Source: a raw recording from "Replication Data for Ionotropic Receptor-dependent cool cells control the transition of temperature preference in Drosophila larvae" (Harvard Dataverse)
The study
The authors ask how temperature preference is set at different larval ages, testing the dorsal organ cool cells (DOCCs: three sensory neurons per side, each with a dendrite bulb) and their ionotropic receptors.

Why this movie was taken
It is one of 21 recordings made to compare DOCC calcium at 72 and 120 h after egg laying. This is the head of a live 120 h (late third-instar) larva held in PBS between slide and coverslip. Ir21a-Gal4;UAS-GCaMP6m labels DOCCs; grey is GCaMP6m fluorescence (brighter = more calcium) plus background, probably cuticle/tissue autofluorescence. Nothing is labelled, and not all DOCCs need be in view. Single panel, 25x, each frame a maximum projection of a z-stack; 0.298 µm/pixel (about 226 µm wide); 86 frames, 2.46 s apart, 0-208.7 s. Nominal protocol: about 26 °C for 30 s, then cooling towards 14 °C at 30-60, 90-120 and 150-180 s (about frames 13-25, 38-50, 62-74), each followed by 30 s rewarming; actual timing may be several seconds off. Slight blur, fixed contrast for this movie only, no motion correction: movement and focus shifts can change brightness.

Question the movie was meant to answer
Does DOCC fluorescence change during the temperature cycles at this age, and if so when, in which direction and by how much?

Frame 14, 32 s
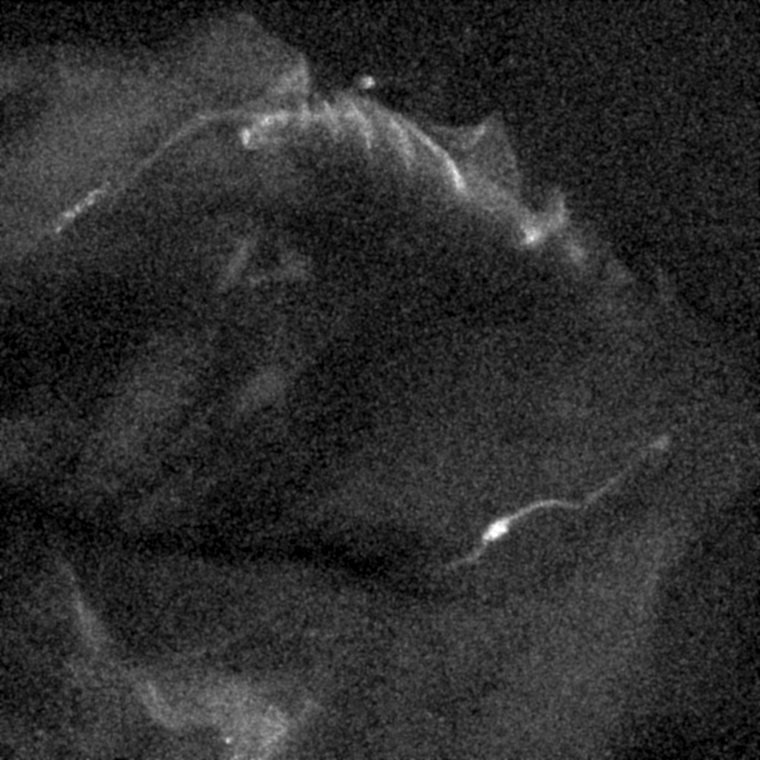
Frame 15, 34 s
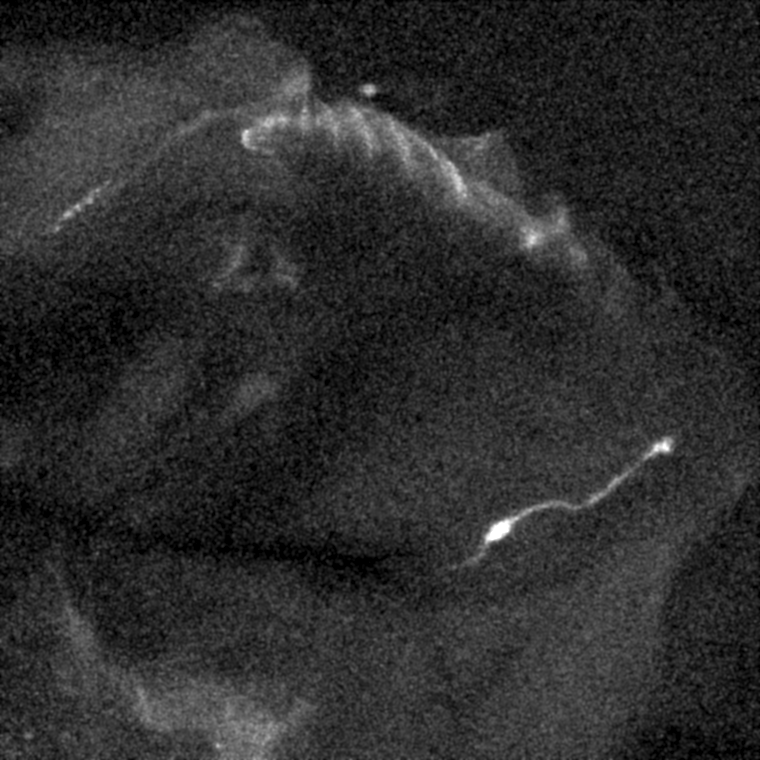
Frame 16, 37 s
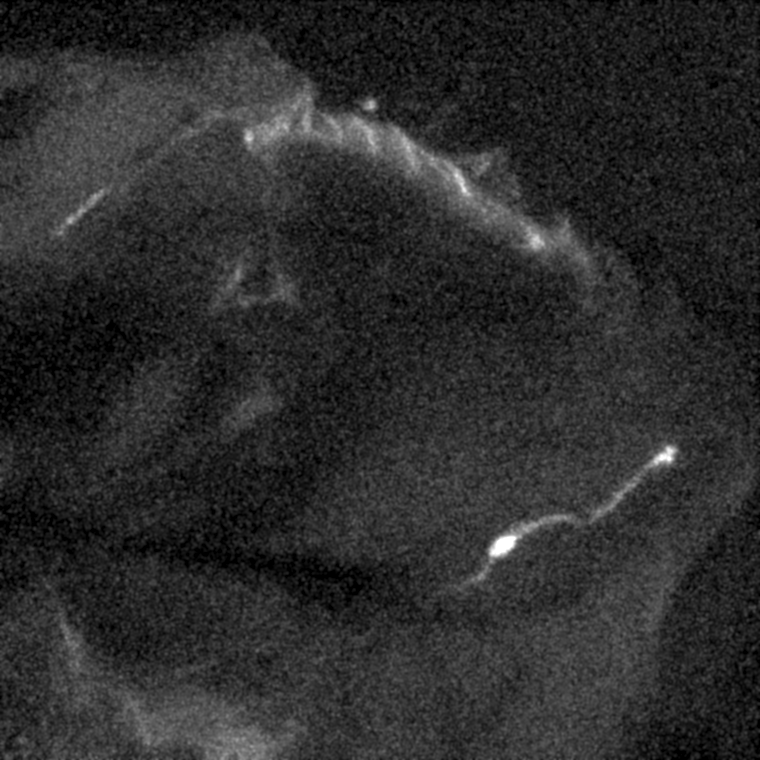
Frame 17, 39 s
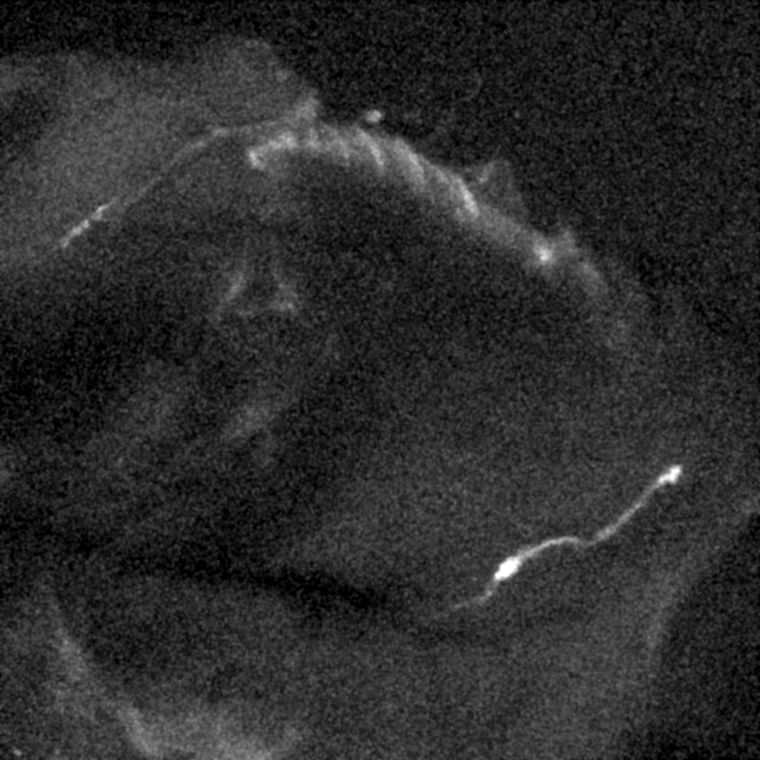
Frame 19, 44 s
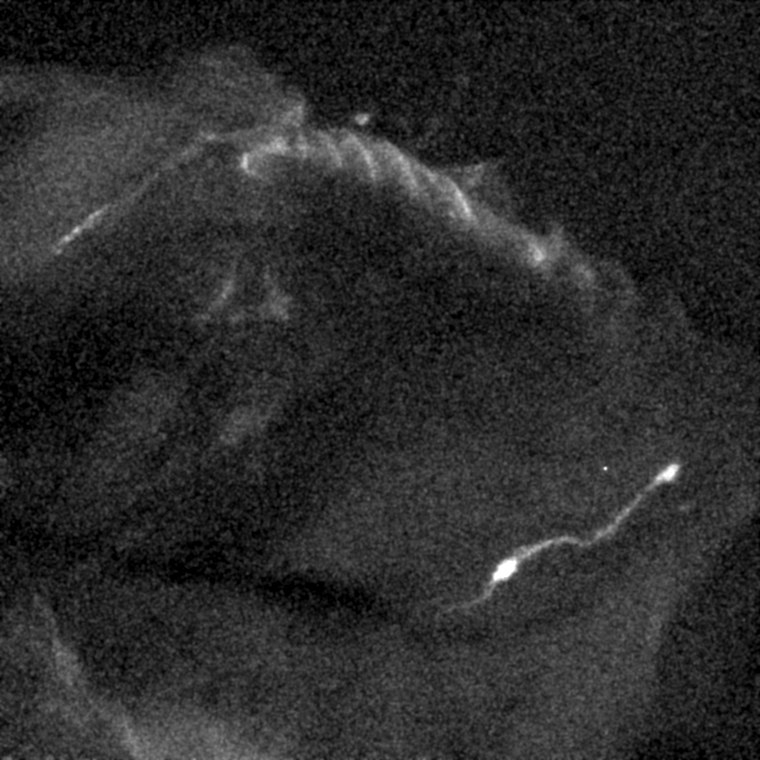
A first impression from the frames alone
The response window narrows at both ends across three nominally identical coolings. Seen: relative to the background steps that probably mark the stage turning, the soma's half-rise is delayed by about 2, 8 and 16 s, and its half-fall comes about 15, 8 and 6 s after rewarming starts. The active window shrinks from about 45 to 31 to 22 s, and the third rise is more gradual than the first. The midpoints of the three responses stay roughly one stage cycle apart, so the window shrinks around a fixed phase instead of drifting. A slower trigger alone, or a growing stage delay, would move both edges the same way. Inference: either the neuron needs deeper cold each time (threshold adaptation over about a minute), or the whole temperature waveform at the tissue becomes warmer or shallower. The notes say a second 120 h recording shows nearly the same narrowing.

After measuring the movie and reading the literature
Cool cells respond for less time each cycle
In five of six recordings of fruit fly larvae, cool-sensing cells responded for a shorter time at each of three supposedly identical coolings; uneven cooling is the likelier cause, but without the temperature record a change in the cells cannot be ruled out.

The test that would decide the cause, calcium against measured temperature for each cycle, could not be run: no temperature trace was available. What follows separates what is seen from what is inferred.

Seen. Dorsal organ cool cells raise calcium on cooling and lose it on warming. In this 120 h larva the soma stays above half-height for 44.5, 31.3 and 21.8 s over three nominally identical coolings (noise SD about 0.2 s). It comes on 0.5, 7.1 and 14.1 s after nominal cooling and goes off 15.0, 8.3 and 5.9 s after nominal rewarming, with midpoints 60 and 62 s apart. The bulb and the unsaturated dendrite agree, so clipping is not the cause. Background steps stay within about 3 s of nominal, so a growing stage lag does not explain it. A more gradual third rise is not secure.

The narrowing appears in 5 of 6 movies: three at 120 h and two at 72 h. The sixth is too dim to time. In the four others the first cycle was timed on pooled ganglion signal; single-cell support covers cycles 2 to 3 only, in 5 of 5 cleanly tracked somata. Maximum projection could hide a cell leaving the stack, and raw stacks were unavailable; agreement of soma, dendrite and bulb argues against it. The movie is the whole recording except possibly its last stack, so excerpting is not a concern.

Inferred. Either the cells need deeper cold each time, or tissue is warmer in later cycles. I favour the second (about 70%). The schedule is similar in five larvae of two ages, and the cooler is shared. It is a plate on a small heat sink at 2 A, range 'typically' 26-14 C. A 2022 paper with this type of cooler says recordings begin at room temperature and rewarm to 26-28 C. A fixed-threshold thermal model fits within 0.3-1.0 s rms with drift, but has nearly as many parameters as data.

Against this reading: without drift the model misses the main movie by 2.7 s rms, and fitted drift is small in three movies. Background cooling steps grow in three movies, which does not suggest shallower cooling, though brightness is confounded. Pooled soma rest signal fell after the first rewarming in 5 of 5 readable movies, but only slightly in one, and the main movie's bulb did not follow. Adaptation would also lower it. The paper's near-steady signal in constant cold concerns amplitude and excludes no threshold shift, so adaptation keeps about 20%.

Nearest paper: PMC9701816, which times activation and deactivation in the first cycle only. What is left is a caution: compare cycles against measured temperature.

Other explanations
(a) Cell-intrinsic shift of threshold by cold over about a minute: predicts later on, earlier off and lower rest signal too. Not excluded; about 20%. For: 5 of 6 movies. Against, weakly: same pattern at both ages; the signal only subtly declined in 60 s of steady cold at 72 h, which concerns amplitude, not threshold.
(b) Both together: possible, not separable.
(c) Rate sensitivity with cooling or warming speed differing between cycles: still a stimulus change; not separable.
(d) Saturation/contrast: rejected (unsaturated dendrite and fixed threshold).
(e) Bleaching: unlikely as main cause. Soma peaks 0.84, 0.80, 0.77 are clip-limited, so they cannot measure it; the bulb fell 0.64, 0.55, 0.53 while its half-width at peak-normalised threshold fell 44.5 to 24.3 s. Bleaching does not delay onset by 14 s.
(f) Movement or focus: unlikely. Soma moved about 40 px in cycle 1 but little in cycles 2-3, which still differ by 9.5 s; soma, dendrite and bulb agree. Axial movement could not be measured.
(g) Growing lag of the stage: rejected for the main movie (steps within 3 s; falls come earlier, not later).
(h) Pooling or projection: a maximum projection could drop a cell leaving the stack, and pooled boxes could swap cells. The main movie has one clear cell, and 5 of 5 cleanly tracked somata elsewhere narrowed from cycle 2 to 3, so pooling is not the cause of that part.

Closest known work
NEAREST, PMC9701816 (opened, passages): same type of cooler and 3 x 30 s cycles; states start at room temperature and rewarming to 26-28 C; measures DOCC activation and deactivation half-times, in the first cycle only. What is left as new: the cycle-to-cycle narrowing itself, counted in 5 of 6 movies, with its cause open.
PMC11459462 (opened, part): same cooler; cites A-type and B-type DOCCs activating at about 32 and 26 C on ramps. No narrowing found in the parts read.
PMC8055001 (opened): source.
PMC4851551 (opened, passages): sinusoidal 14-20 C DOCC responses; no narrowing found in passages read.
PMC10641456 (opened, passages): DOCCs across stages, PID-controlled small sine waves; normalised responses essentially the same across development.
PMC11603155 and PMC7322292 (not opened): experience-dependent thermosensory changes in C. elegans; a parallel only.

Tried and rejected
Automatic peak tracking lost cells in dim or moving frames, mainly cycle 1; used only for cycles 2-3 of cells followed without a visible dropout. Timing otherwise from region-based top-pixel signals, so single-cell first-cycle timing outside the main movie remains missing. Whole-frame brightness as a thermometer: inconsistent between movies. 18_1328: box signal was noise; registration gave partial, mask-dependent timings. Clipped soma cross-checked in unsaturated dendrite. Literature searches found no direct report of repeated-cooling adaptation in DOCCs, among titles and abstracts of open papers only.

